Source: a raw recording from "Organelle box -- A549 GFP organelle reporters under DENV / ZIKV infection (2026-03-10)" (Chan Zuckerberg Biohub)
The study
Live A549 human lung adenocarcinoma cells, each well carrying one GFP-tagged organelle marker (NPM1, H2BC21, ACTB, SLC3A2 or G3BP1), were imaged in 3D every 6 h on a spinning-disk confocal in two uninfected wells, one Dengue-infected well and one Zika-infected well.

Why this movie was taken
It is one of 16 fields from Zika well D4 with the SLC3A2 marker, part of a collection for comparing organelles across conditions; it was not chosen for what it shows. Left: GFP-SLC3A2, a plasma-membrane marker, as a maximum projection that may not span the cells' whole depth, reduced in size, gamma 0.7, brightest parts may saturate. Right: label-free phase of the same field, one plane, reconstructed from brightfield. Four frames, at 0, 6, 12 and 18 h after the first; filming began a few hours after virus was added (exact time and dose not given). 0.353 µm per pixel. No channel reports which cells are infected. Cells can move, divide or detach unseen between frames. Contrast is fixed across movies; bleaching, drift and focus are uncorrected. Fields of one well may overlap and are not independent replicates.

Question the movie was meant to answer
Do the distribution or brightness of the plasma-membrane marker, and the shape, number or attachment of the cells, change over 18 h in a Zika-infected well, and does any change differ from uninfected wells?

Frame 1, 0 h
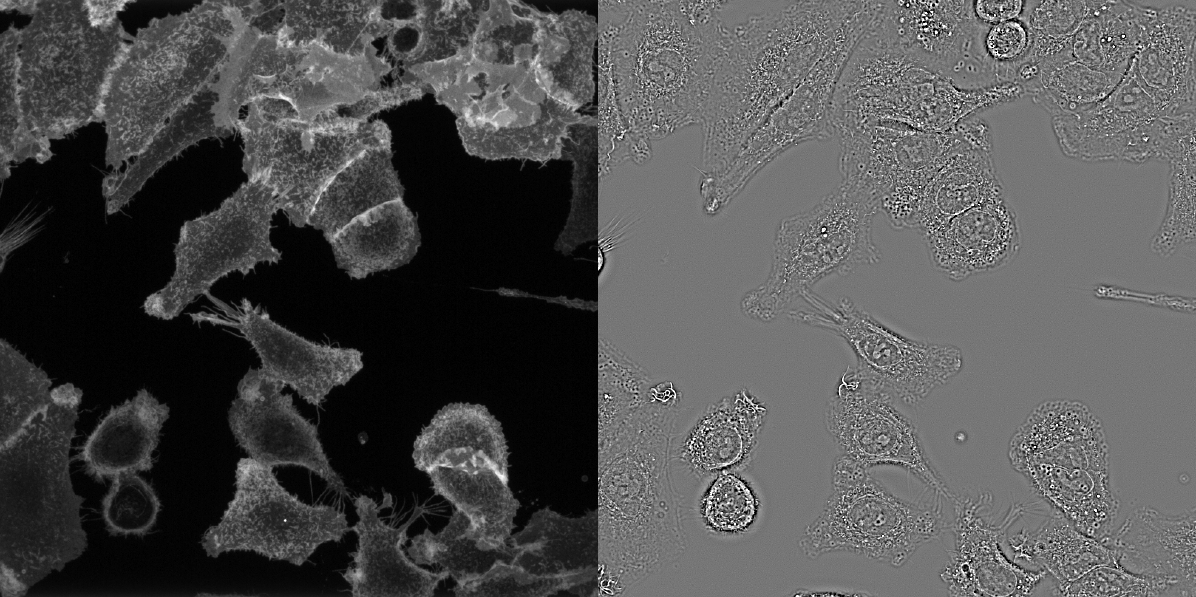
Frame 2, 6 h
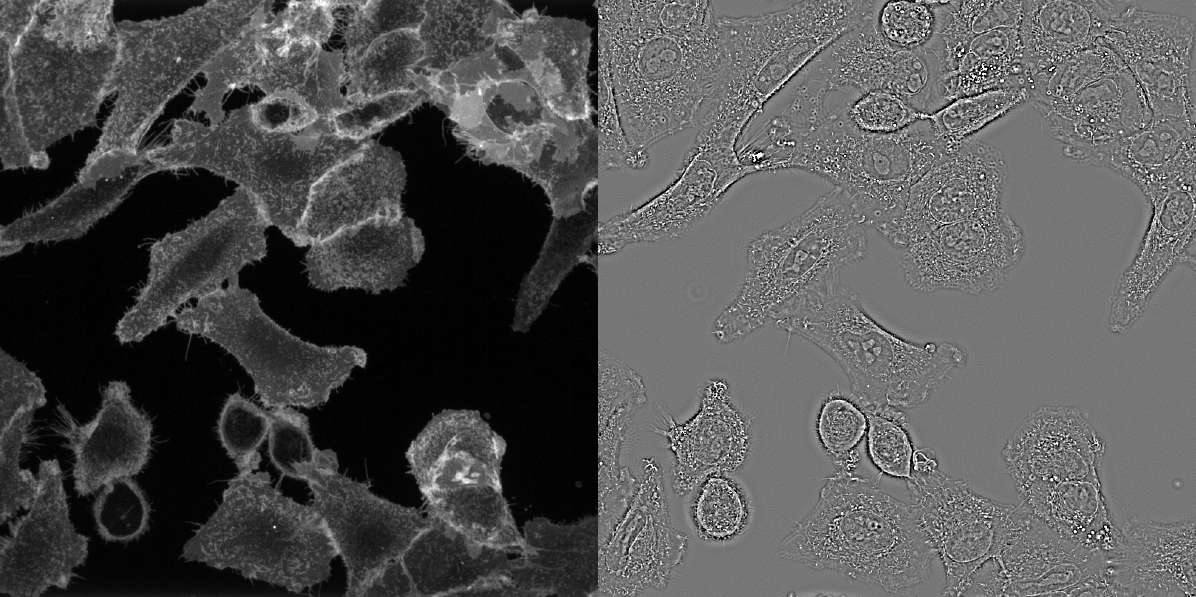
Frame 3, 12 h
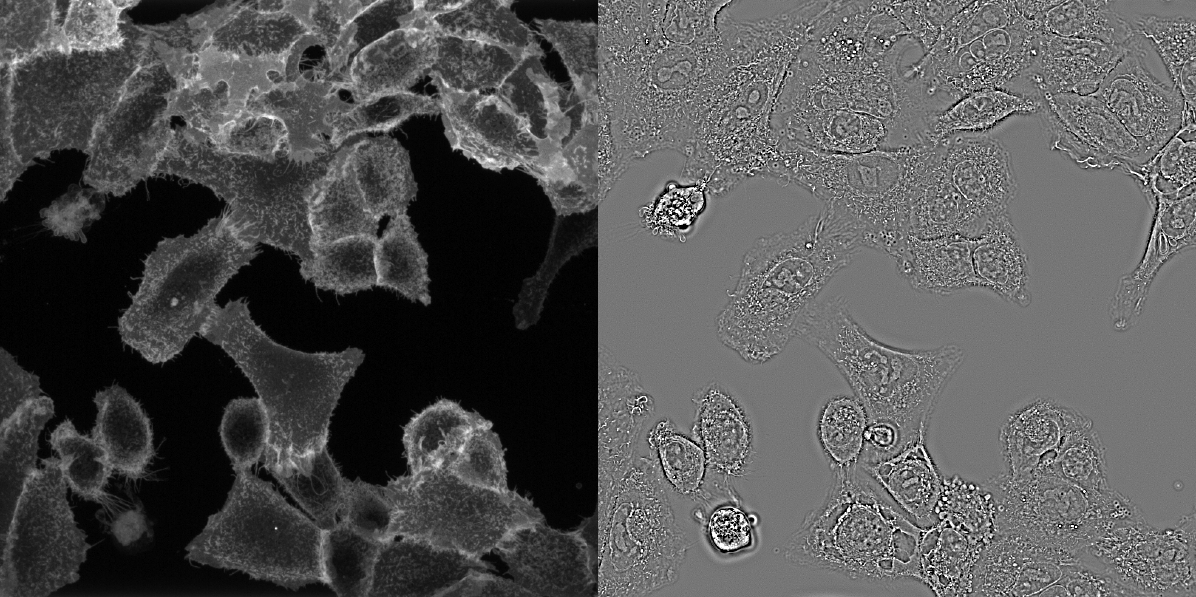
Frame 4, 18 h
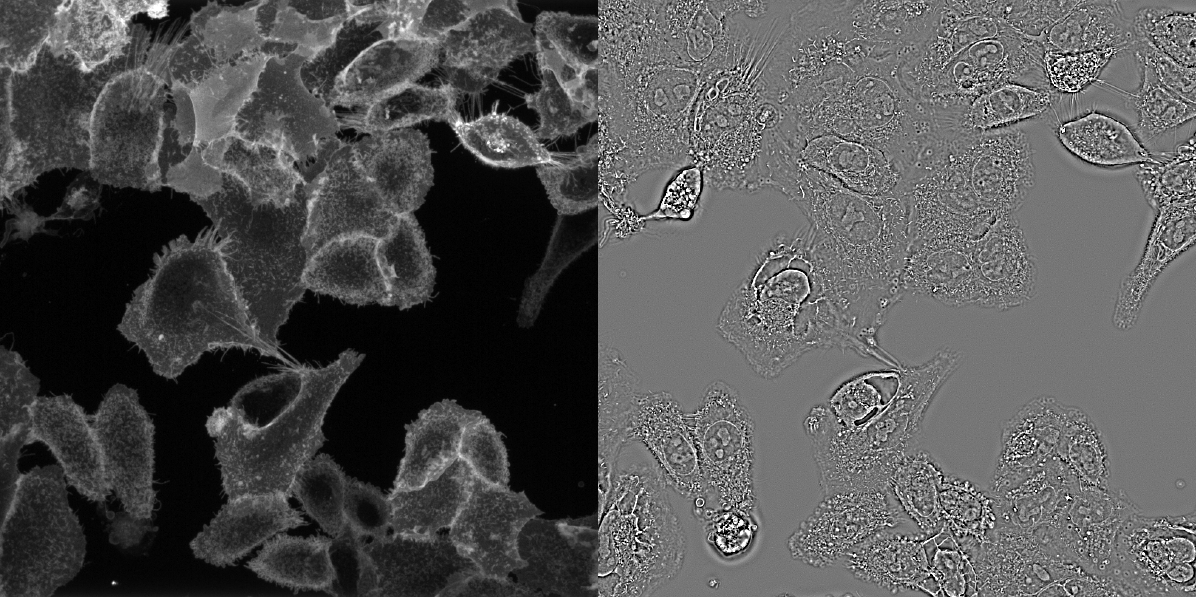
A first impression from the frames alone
A probable recent daughter cell may have been enclosed by its spread neighbour. At 6 h two similar compact cells, probably daughters, sit below the respread cell. At 12 h one remains rounded against its edge. At 18 h nearly the same place holds an oval chamber with a smooth SLC3A2 rim inside the respread cell's outline, and phase shows a refractile, nucleated-looking body in it. In other work, rounding at mitosis can promote entosis in adherent cells, so a slow-spreading daughter is a plausible inner cell. One point against this is that the chamber is dark in SLC3A2, whereas an enclosed marked cell might be expected to show its own membrane as a second ring. The respread cell may instead have grown around a tall compact cell whose top lies above the projected depth.

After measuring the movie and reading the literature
Compact cell beside, perhaps not inside, its neighbour
One compact cell, probably newly divided, ends up nestled in a bay of a spreading neighbour; these flattened pictures do not show that the neighbour swallowed it, and cannot rule out that it partly has.

The decisive test, whether host membrane closes above and below the cell, cannot be run: only a maximum projection of uncertain depth is available. One membrane test also came out against my reading, given below.

Cells round up to divide and daughters normally flatten again. In a few lines a daughter can burrow into a spread neighbour (entosis). The first reader asked whether that happened here.

What is seen, in one cell of one movie: a spread cell at 0 h is replaced by two compact cells at 6 h; division is inferred. The left one touches a spread neighbour at 12 h. At 18 h a smooth-rimmed oval lies 12.8 um away in that neighbour's edge, holding a granular body with a nucleolus, with the host nucleus outside. That it is the same cell is inferred.

Against enclosure: the dark interior is ordinary for tall compact cells, which occur in infected and uninfected fields, and 0 of 746 interior pixels reach even the 1st percentile of the host sheet. The second test is limited to the projected depth, and compact cells' own undersides are also dim, so membrane under a tall cell may be under-reported. The host nucleus is not crescent-shaped. A neighbouring cell in the same frame, followed with a single nucleus to 12 h, shows a similar bordered body and cavities at 18 h, so this phase appearance does not require a cell inside a cell; that is one comparison.

For wrapping or enclosure: I first read the free margin as one membrane. Denser sampling does not bear that out: 9 of 22 free-margin rays have a second peak within 10 px, against 17 of 112 in compact daughters at 6 and 12 h, and a partial inner ridge crosses 6 of 72 rays. These may be ruffles, retraction fibres or a sloping cell margin, or real apposed membranes. A missing second ring is weak evidence, because inner and vacuole membranes lie close together early in entosis.

I put a cell abutting a moulded neighbour at about 65%, partial wrapping at 17% and full enclosure at 10%. An uninfected field has a look-alike, but its own geometry is unresolved, so it shows only that the appearance is not confined to the Zika well.

The projection can produce the dark chamber look and could hide closure above it; a single phase plane could create or exaggerate the cavities. Zika vacuoles are reported in other cells, but nothing shows this cell is infected, and my cavity detector missed a visible case.

No paper accompanies the record. Daughters entering adherent neighbours are published with far stronger evidence in 16HBE, MCF7 and HCT116. Nothing new is established here. The full z-stack at 18 h would settle it.

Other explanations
(1) Partial wrapping or early entotic invasion, about 17%. For: contact around about two thirds of the outline, doubled free-margin peaks in 9 of 22 rays, partial inner ridge. Against: no host-level sheet over the interior. (2) Full enclosure, about 10%. For: the same marks. Against: 0 of 746 interior pixels at host level; host nucleus lobed, not crescent; no ring at 9 points facing the cavities. Not excluded: closure above the projected depth. (3) Host vacuole or fluid cavity, about 4%: the nucleolus-bearing body beside a separate host nucleus is against it. (4) Projection or phase-plane artefact, about 4% for the whole structure; the dark centre itself is expected for tall cells, and the cavities may depend on the one phase plane, since both clear cases are at 18 h. Cavities as vacuoles, stress-related or viral, or as clefts: undecided.

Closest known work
Nearest: PMC5505699 (opened), time-lapse of mitotic cells or daughters entering adherent neighbours in Cdc42-depleted 16HBE and in untreated MCF7 and HCT116. Same: compact daughter beside a spread host. Differs: there internalisation is shown by confocal and CLEM; A549 did not appear in the passages read. Left as new: nothing established; an A549 case would be a new cell line only. PMC5624876 (opened): entosis stages in adherent A431 and MCF7, with crescent host nucleus and full membrane cover, neither seen here; its first stage has inner membrane close to the vacuole membrane, so a missing second ring is weak evidence. PMC4648412 (opened): cell-in-cell rates in suspension, lung lines H820 and H441. PMC6002405 (opened): CDKN2A and cell-in-cell; no match for A549 or lung. PMC9555206 (opened): Zika-induced vacuoles in neural progenitors, bearing only on the cavities.

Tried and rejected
Free-margin membrane count: rejected as evidence against enclosure because the 5-degree scan went the other way. Host-sheet test: depth-limited. Bright overlap or contact patches elsewhere do show (198, 215 and 251 units), but compact cells' own centres read only about 23-36 here, so membrane under a tall cell may be under-reported. Dark-centre detector over 24 frames of 6 movies: found the target and ordinary compact cells, as well as empty holes, but missed the uninfected2_12 look-alike. Cavity detector: flagged the target and one gap, missed the second cavity cell in this field; its zeros are not evidence. Polar profile of the uninfected1_6 daughter was mis-centred and not used. The free/contact split in a check is crude and mislabels some rays near filopodia. No infected versus uninfected rate comparison was possible.

